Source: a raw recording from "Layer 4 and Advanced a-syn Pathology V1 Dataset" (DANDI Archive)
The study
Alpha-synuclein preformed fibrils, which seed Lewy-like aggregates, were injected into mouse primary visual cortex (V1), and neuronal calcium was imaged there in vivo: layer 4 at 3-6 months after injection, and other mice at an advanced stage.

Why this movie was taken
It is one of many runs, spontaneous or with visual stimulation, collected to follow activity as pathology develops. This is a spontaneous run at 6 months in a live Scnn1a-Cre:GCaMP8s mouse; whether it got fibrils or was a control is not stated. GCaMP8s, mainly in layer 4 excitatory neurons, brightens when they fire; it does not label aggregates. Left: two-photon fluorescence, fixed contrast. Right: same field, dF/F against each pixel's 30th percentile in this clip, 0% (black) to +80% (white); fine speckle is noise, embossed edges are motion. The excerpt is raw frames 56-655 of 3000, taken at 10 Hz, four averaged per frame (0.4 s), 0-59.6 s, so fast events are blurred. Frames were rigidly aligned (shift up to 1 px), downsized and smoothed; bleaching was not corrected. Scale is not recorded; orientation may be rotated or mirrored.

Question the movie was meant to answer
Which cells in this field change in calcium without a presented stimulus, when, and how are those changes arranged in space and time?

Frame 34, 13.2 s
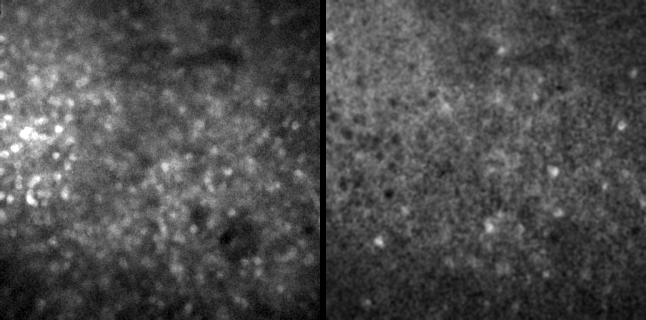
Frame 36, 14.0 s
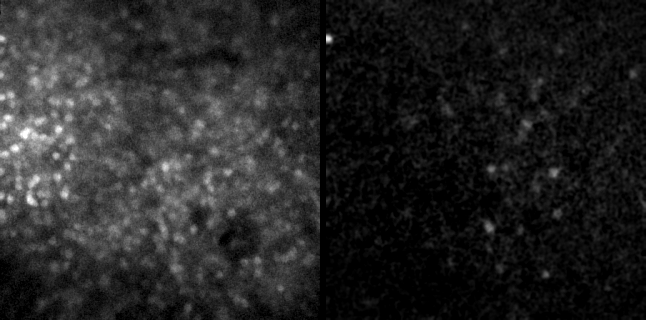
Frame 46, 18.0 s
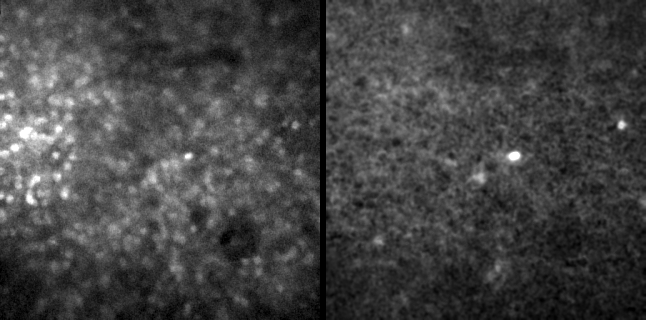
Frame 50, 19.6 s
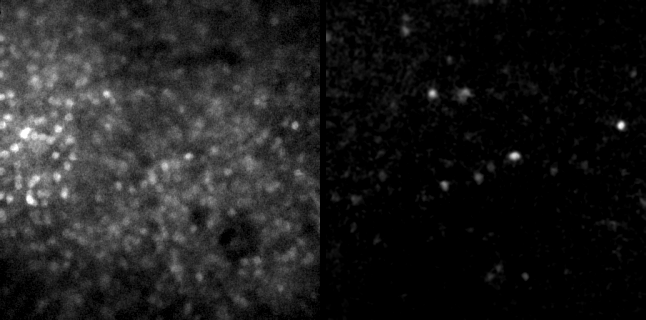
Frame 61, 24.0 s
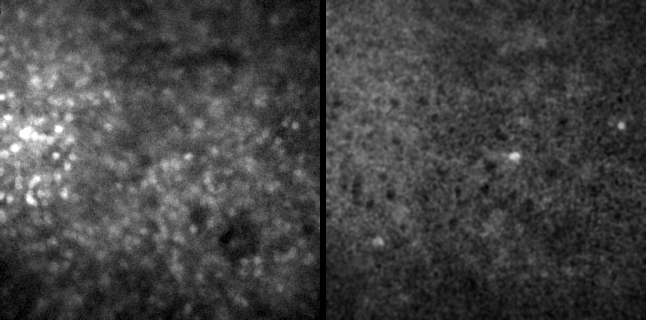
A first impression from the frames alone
A small core of layer 4 neurons is recruited again and again, so the cells are not different in every bout. Seen: by eye at close-up, soma-sized signals return to the same places across bouts. One mid-field soma appears at about 13.6-14.0, 19.6, 35.6-38.0, 45.6, 50.8 and 56.0 s. A second appears at about 19.6, 25.2-26.0, 35.6-37.2 and 50.8-59.6 s. A third, beside the strong soma of 18 s, appears at about 18.0-19.6, 37.2-38.0 and 44.8-45.6 s. Many other labelled somata never stand out. This weakens the summary's statement that different cells are recruited each time. Known: cortical firing rates are usually very unequal, with a few cells contributing many spikes. Inference: these cells may sit close to threshold or receive stronger recurrent input. Chance reuse within a small set of excitable, in-focus cells is the simpler alternative.

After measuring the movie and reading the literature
Two neurons recur often; most burst members change
In one minute of unprompted activity in mouse visual cortex, two nerve cells joined five and seven of nine bursts, but 55 of the 74 cells that clearly lit up in a burst did so in only one.

Limits first. The decisive tests, all 3000 full-rate frames and a repeat run of the same field, could not be run: only a 60 s excerpt exists here and the other clips of this mouse show other fields. Two tests came out against a 'core': in the active pool, as many cells as chance predicts join three or more bouts (7 against 5.8, p 0.35), and the inequality disappears without two cells (p 0.14).

What is seen is that all three somata the reader followed do recur. After undoing the display scaling, re-registering and regressing out local neuropil, A has clear onsets in 7 of 9 bouts, B in 5 and C in 3. Footprints coincide from event to event (centroid scatter at most 0.75 px, median correlation 0.80-0.89), so these are not neighbours confused for one cell; 2 of 14 other frequent cells checked alongside do fail (12 of 14 pass, the named three included). B's last listed times are mostly decay.

Membership otherwise changes: 55 of 74 participating cells join one bout only, and overlap between bouts is what chance gives among active cells (0.209 against 0.206). A's seven bouts exceed an equal pool (p 0.0003). Compared with all 443 cells of similar brightness and contrast, an active subset persists between halves (14 cells against 6.2 expected; 12 against 5.5 without the top two). So 'different cells each time' is too absolute, but 'a small core' overstates two outliers. The frequent cells are not significantly clustered mid-field.

None of 5 other movies exceeds the equal-pool model at the strict threshold; 2 of 5 exceed the visibility-matched one, and half-to-half recurrence is barely significant in 1 of 5. Power is modest (53% for five bouts).

Could processing produce it? Rigid alignment and smoothing cannot create matching, separate events at one soma, but smoothing mixes close cells, as the two failures suggest. Averaging four frames merges fast events, so counts are lower bounds. Excerpting matters most: one minute can make two cells look exceptional that are merely in an active phase. Optical projection within the section thickness is not resolved here. Eight-bit contrast hides little (0.09% saturated).

Cause is untested. A is among the brightest, highest-contrast cells, so visibility contributes; threshold, thalamic and recurrent input cannot be told apart. Ensemble structure depends on threshold (p 0.005, 0.08, 0.62). No synuclein link can be drawn.

The kind is known: layer 4 slice coactivations reuse 64% of neurons (PMC2597736) and V1 layer 2/3 ensembles hold core neurons for weeks (PMC8376248). Only the weak overlap here differs, in one movie.

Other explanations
(1) Neighbouring somata mistaken for one: against it for A, B, C, footprints agree; for it, 2 of 14 frequent cells fail. About 3% for the named three.

(2) Chance reuse in an equally excitable active pool: against, the variance and maximum in the main movie. For, it accounts for all cells but the top two, for the count with three or more bouts (p 0.35), and for all five other movies. About 20% as the whole account.

(3) Visibility only: for, counts correlate with brightness (rho 0.23) and contrast (rho 0.27) and A is at the 96th percentile of both. Against, matched shuffles leave an excess. Strata are coarse, so it contributes and is not excluded.

(4) A specific recurring ensemble: for, bouts at 13.2, 18.4, 35.2 and 49.8 s resemble one another (r 0.09-0.41, picked after seeing the matrix), and fixed-margin p is 0.005 at z6. Against, p 0.08 at z8 and 0.62 at z10, and mean bout-to-bout response correlation is -0.028. About 15%, not exclusive of the main account.

(5) Slow decay counted twice: onsets were counted, and merging the 35 and 38 s bouts changes nothing. It does explain B's last listed times.

(6) Fibril pathology: untestable, group not stated.

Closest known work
Nearest: PMC2597736 (passages read), layer 4 in thalamocortical slices: pairs of spontaneous coactivations share 64.2% of neurons, far above reshuffles. Same: layer 4 cells recur across spontaneous events. Differs: slice of young somatosensory cortex with strong overlap; here, in vivo V1, overlap is about 21% and at chance among active cells. Left as new: only that low-overlap contrast, in one minute of one mouse, with different overlap definitions.

PMC8376248 (passages read): awake V1 layer 2/3 ensembles with 'core' neurons lasting weeks (68%). Same: recurring cells in spontaneous V1 activity. Differs: layer, sessions, ensemble detection.

PMC6737089 (passages read): layer 4 and layer 2/3 spontaneous ensembles in auditory cortex vary greatly in size. Differs: passages do not address which cells recur.

PMC8643497 (passages read): striatal fibrils, S1 layer 2/3, raised spontaneous activity. Differs: region, layer, no per-cell recurrence in the passages read.

PMC4338011 (passages read): V1 layer 2/3 spontaneous correlations awake and anaesthetised; not recurrence.

PMC5603709 (search abstract only): skewed spike-rate distribution in auditory cortex.

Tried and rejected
- Rolling-baseline traces pull long events down, so onsets were used.
- Loose threshold (z4, 10%): 0.14 false events per off-soma point against 0.83 per soma, so claims rest on z6, 15%.
- 'Mid-field core': the 11 most frequent cells at the loose threshold span x 69-297; clustering not significant (nearest neighbour p 0.10, spread p 0.06).
- Ensemble structure fails at stricter thresholds.
- Matching cells to the other clips of mouse 1004 failed.
- 'Three or more bouts' as a core criterion: not above the active-pool null (p 0.35).

